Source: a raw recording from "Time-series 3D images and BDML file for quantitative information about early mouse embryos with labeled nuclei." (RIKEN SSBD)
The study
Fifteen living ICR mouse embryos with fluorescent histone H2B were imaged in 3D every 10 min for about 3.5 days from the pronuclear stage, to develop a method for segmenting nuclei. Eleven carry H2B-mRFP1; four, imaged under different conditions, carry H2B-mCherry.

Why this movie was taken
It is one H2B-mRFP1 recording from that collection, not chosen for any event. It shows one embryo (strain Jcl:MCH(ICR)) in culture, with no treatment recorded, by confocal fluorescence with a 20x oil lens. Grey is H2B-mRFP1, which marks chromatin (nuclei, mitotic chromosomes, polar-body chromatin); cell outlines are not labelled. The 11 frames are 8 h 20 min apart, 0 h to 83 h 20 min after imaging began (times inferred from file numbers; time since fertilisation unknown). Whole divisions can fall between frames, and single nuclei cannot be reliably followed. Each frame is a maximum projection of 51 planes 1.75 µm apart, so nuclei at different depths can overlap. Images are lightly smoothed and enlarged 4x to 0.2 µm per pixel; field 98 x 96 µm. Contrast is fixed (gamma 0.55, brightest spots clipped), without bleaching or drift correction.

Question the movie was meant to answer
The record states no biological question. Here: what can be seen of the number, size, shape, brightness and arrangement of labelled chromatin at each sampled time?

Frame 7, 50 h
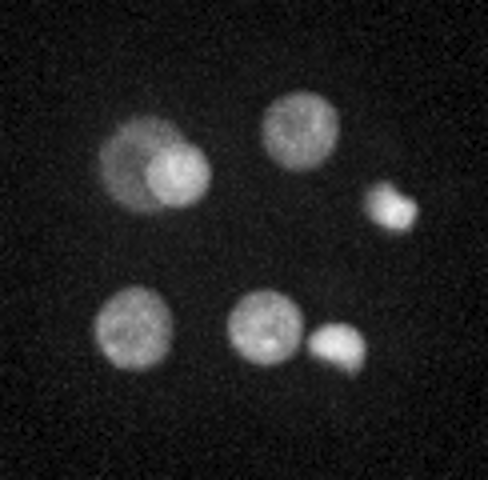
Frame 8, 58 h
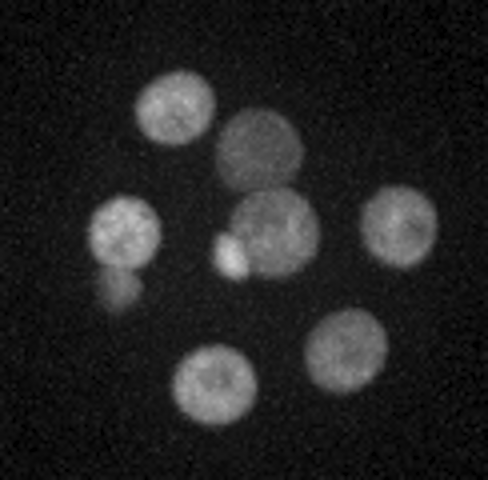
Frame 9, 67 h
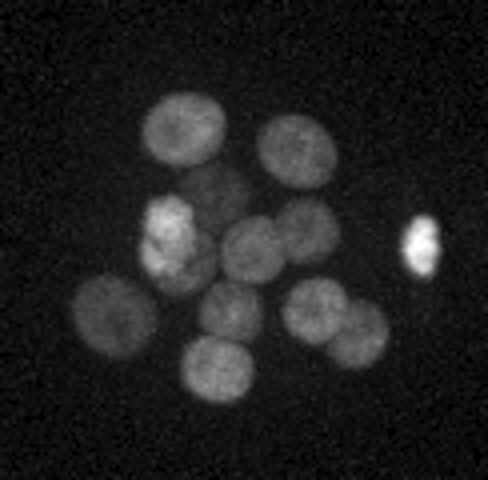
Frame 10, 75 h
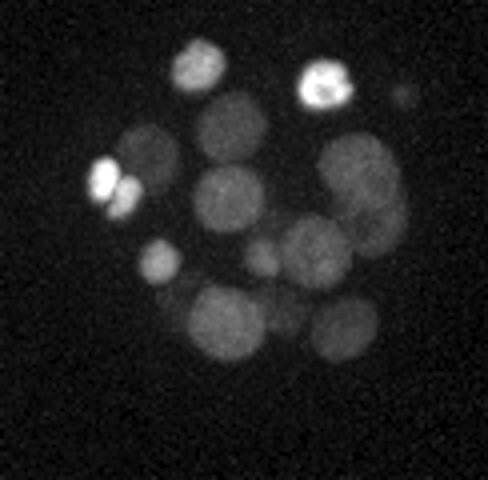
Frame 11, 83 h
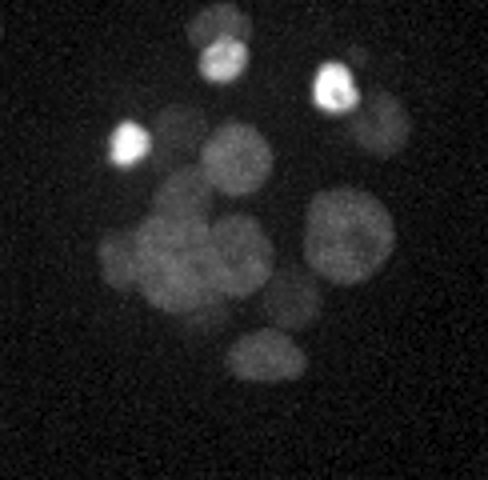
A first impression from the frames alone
Condensed chromatin persists for over 8 h with its ring shape kept. Seen: a ring-like bright body keeps its place and off-centre dim hole from 75 to 83 h, and the smooth body keeps its outline; the brightest far exceed the mitotic chromatin measured in two well-developing embryos. Known: early cleavage mitosis lasts about an hour or so. Inference: these are very probably arrested mitotic or pyknotic cells. A preserved hole suggests a stable structure, such as chromosomes held around a monopolar or end-on spindle, or chromatin collapsed against an envelope as in early apoptosis. The frames do not separate these.

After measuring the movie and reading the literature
Two clumped nuclei seem to persist
In a mouse embryo that was failing to develop, two compact clumps of chromatin, one of them C-shaped, lie in nearly the same places in two pictures taken 8 h 20 min apart, which most likely means dying or stalled cells that stayed put, although nothing between the two pictures was available.

What cannot be tested comes first. The 10-minute stacks are not here, so nothing was followed between 75 and 83 h. There is no depth, and no spindle, mitosis or death marker. The one shape test that could be run was mixed.

The embryo is doing badly: at 75 and 83 h it has far fewer nuclei than embryos 01 and 04 and no blastocyst-like cavity. Four compact bright bodies are detected at 75 h. Two have a partner nearby at 83 h: the ring-like one 2.0 µm away, the smoother one 5.2 µm away. The other two do not (9.2 and 24.4 µm). Elsewhere in the movies with bodies to compare, 21 of 21 lie at least 9.2 µm from the next frame's nearest body, though some of these are ordinary nuclei.

The ring body has an off-centre dim spot and a weak rim on the same side both times, making a C rather than a ring. Its best match to itself is within 30° of no rotation in 9 of 9 settings. Yet its own partner beats all unrelated bodies in only 3 of 9 (4 of 9 for the smooth body). Place and orientation support persistence; shape alone does not prove it. Projection could deepen, fill or fake the opening, and clipping hides rim detail, though it cannot make an unclipped spot.

The brightness claim needs narrowing. Embryo01 has a brighter mitotic-looking body at 42 h. Relative to its own frame, the ring is 7.0-7.5 times the median foreground, against at most 3.3 for 11 bodies in embryos 01 and 04 at 50-83 h. Its crude label is roughly that of one or slightly more than one nucleus, so compaction explains most of it.

Over 500 minutes is longer than normal mitosis, and longer than mean nocodazole-treated mitosis at the 2-cell stage. Dead cells with condensed chromatin persist in mouse blastocysts. I favour a dying cell, or one collapsed after failed mitosis. A live arrest stays possible, since nocodazole-treated 4-cell embryos arrest and then fragment. Cause is untested.

The evident source, PMC7575569, already says embryos 3 and 10 are abnormal, stopping at 9-15 cells; matching this file to embryo 3 is inferred. The passages read do not describe condensed bodies. Embryo10 also has late condensed nuclei, but none can be linked between frames. What is left as new is a description of two bodies in one embryo: an ordinary feature of a failing embryo.

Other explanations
1. Live mitotic arrest throughout (monopolar, or a plate end-on), about 0.23. For: C/ring form; control 4-cell embryos in nocodazole show prolonged arrest and then fragment. Against: 500 min exceeds the mean nocodazole-treated mitosis at the 2-cell stage. The plate-like body at 67 h is 37 µm away and its match to the ring is no better than that of unrelated bodies. Untested: spindle.
2. Different cells condensed at the same place, about 0.08. For: unrelated bodies can match the shape in 6 of 9 settings. Against: 2 bodies keep place together, while 21 of 21 others do not come within 9.2 µm, and best rotation stays near zero.
3. Polar body, about 0.05. Against: a separate faint polar-body-like spot is present in both frames, and crude label is that of a blastomere nucleus. Less well excluded for the smooth body.
4. Imaging artefact, about 0.02. Clipping cannot create an unclipped dim spot; the rest of the embryo changes, so frames are not repeated. Maximum projection can deepen, fill or fake an opening by stacking depths.

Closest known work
Nearest, same embryo set: PMC7575569 (opened, in part): reports embryo 3 as abnormal; what is left is only the description of persistent condensed bodies in it. Nearest biology: PMC8085119 (opened, passages): dead cells with condensed chromatin in mouse blastocysts, some persisting in cavities; fixed, TUNEL-stained, later stage, not live H2B. PMC10965688 (opened, passages): normal and nocodazole mitosis durations in zygotes and 2-cell embryos; drug-treated, earlier. PMC3123354 (opened, passages): metaphase arrest for about 6 h after checkpoint-protein overexpression in zygotes; experimental. PMC4820631 (opened, passages): control embryos in nocodazole at 4-8 cells arrest and fragment; aneuploid cells die by apoptosis; treated. PMC6972754 (opened, passages): live H2B-mCherry imaging links segregation errors to developmental arrest; no persistent body in passages read. PMC7618924 (opened, passages): mitotic slippage in 3 of 255 mouse trophectoderm divisions; the opposite outcome.

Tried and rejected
Shape registration as proof of identity: not robust. Ring's own partner best in 3 of 9 settings, smooth body's in 4 of 9; my earlier single-setting result looked stronger than it was, and 3 of its 15 comparison bodies failed the overlap floor. Repeated frame or clipping as cause: rejected. Absolute brightness across movies: rejected, embryo01 has a brighter mitotic-looking body. Left-hand pair at 75 h against the single body at 83 h: 9.2 µm apart with different outline, not claimed. Small body (160,262) at 75 h: no partner, 24.4 µm. Link to the 67 h plate: not supported, 37 µm. One script failed on a syntax error and gave no result.

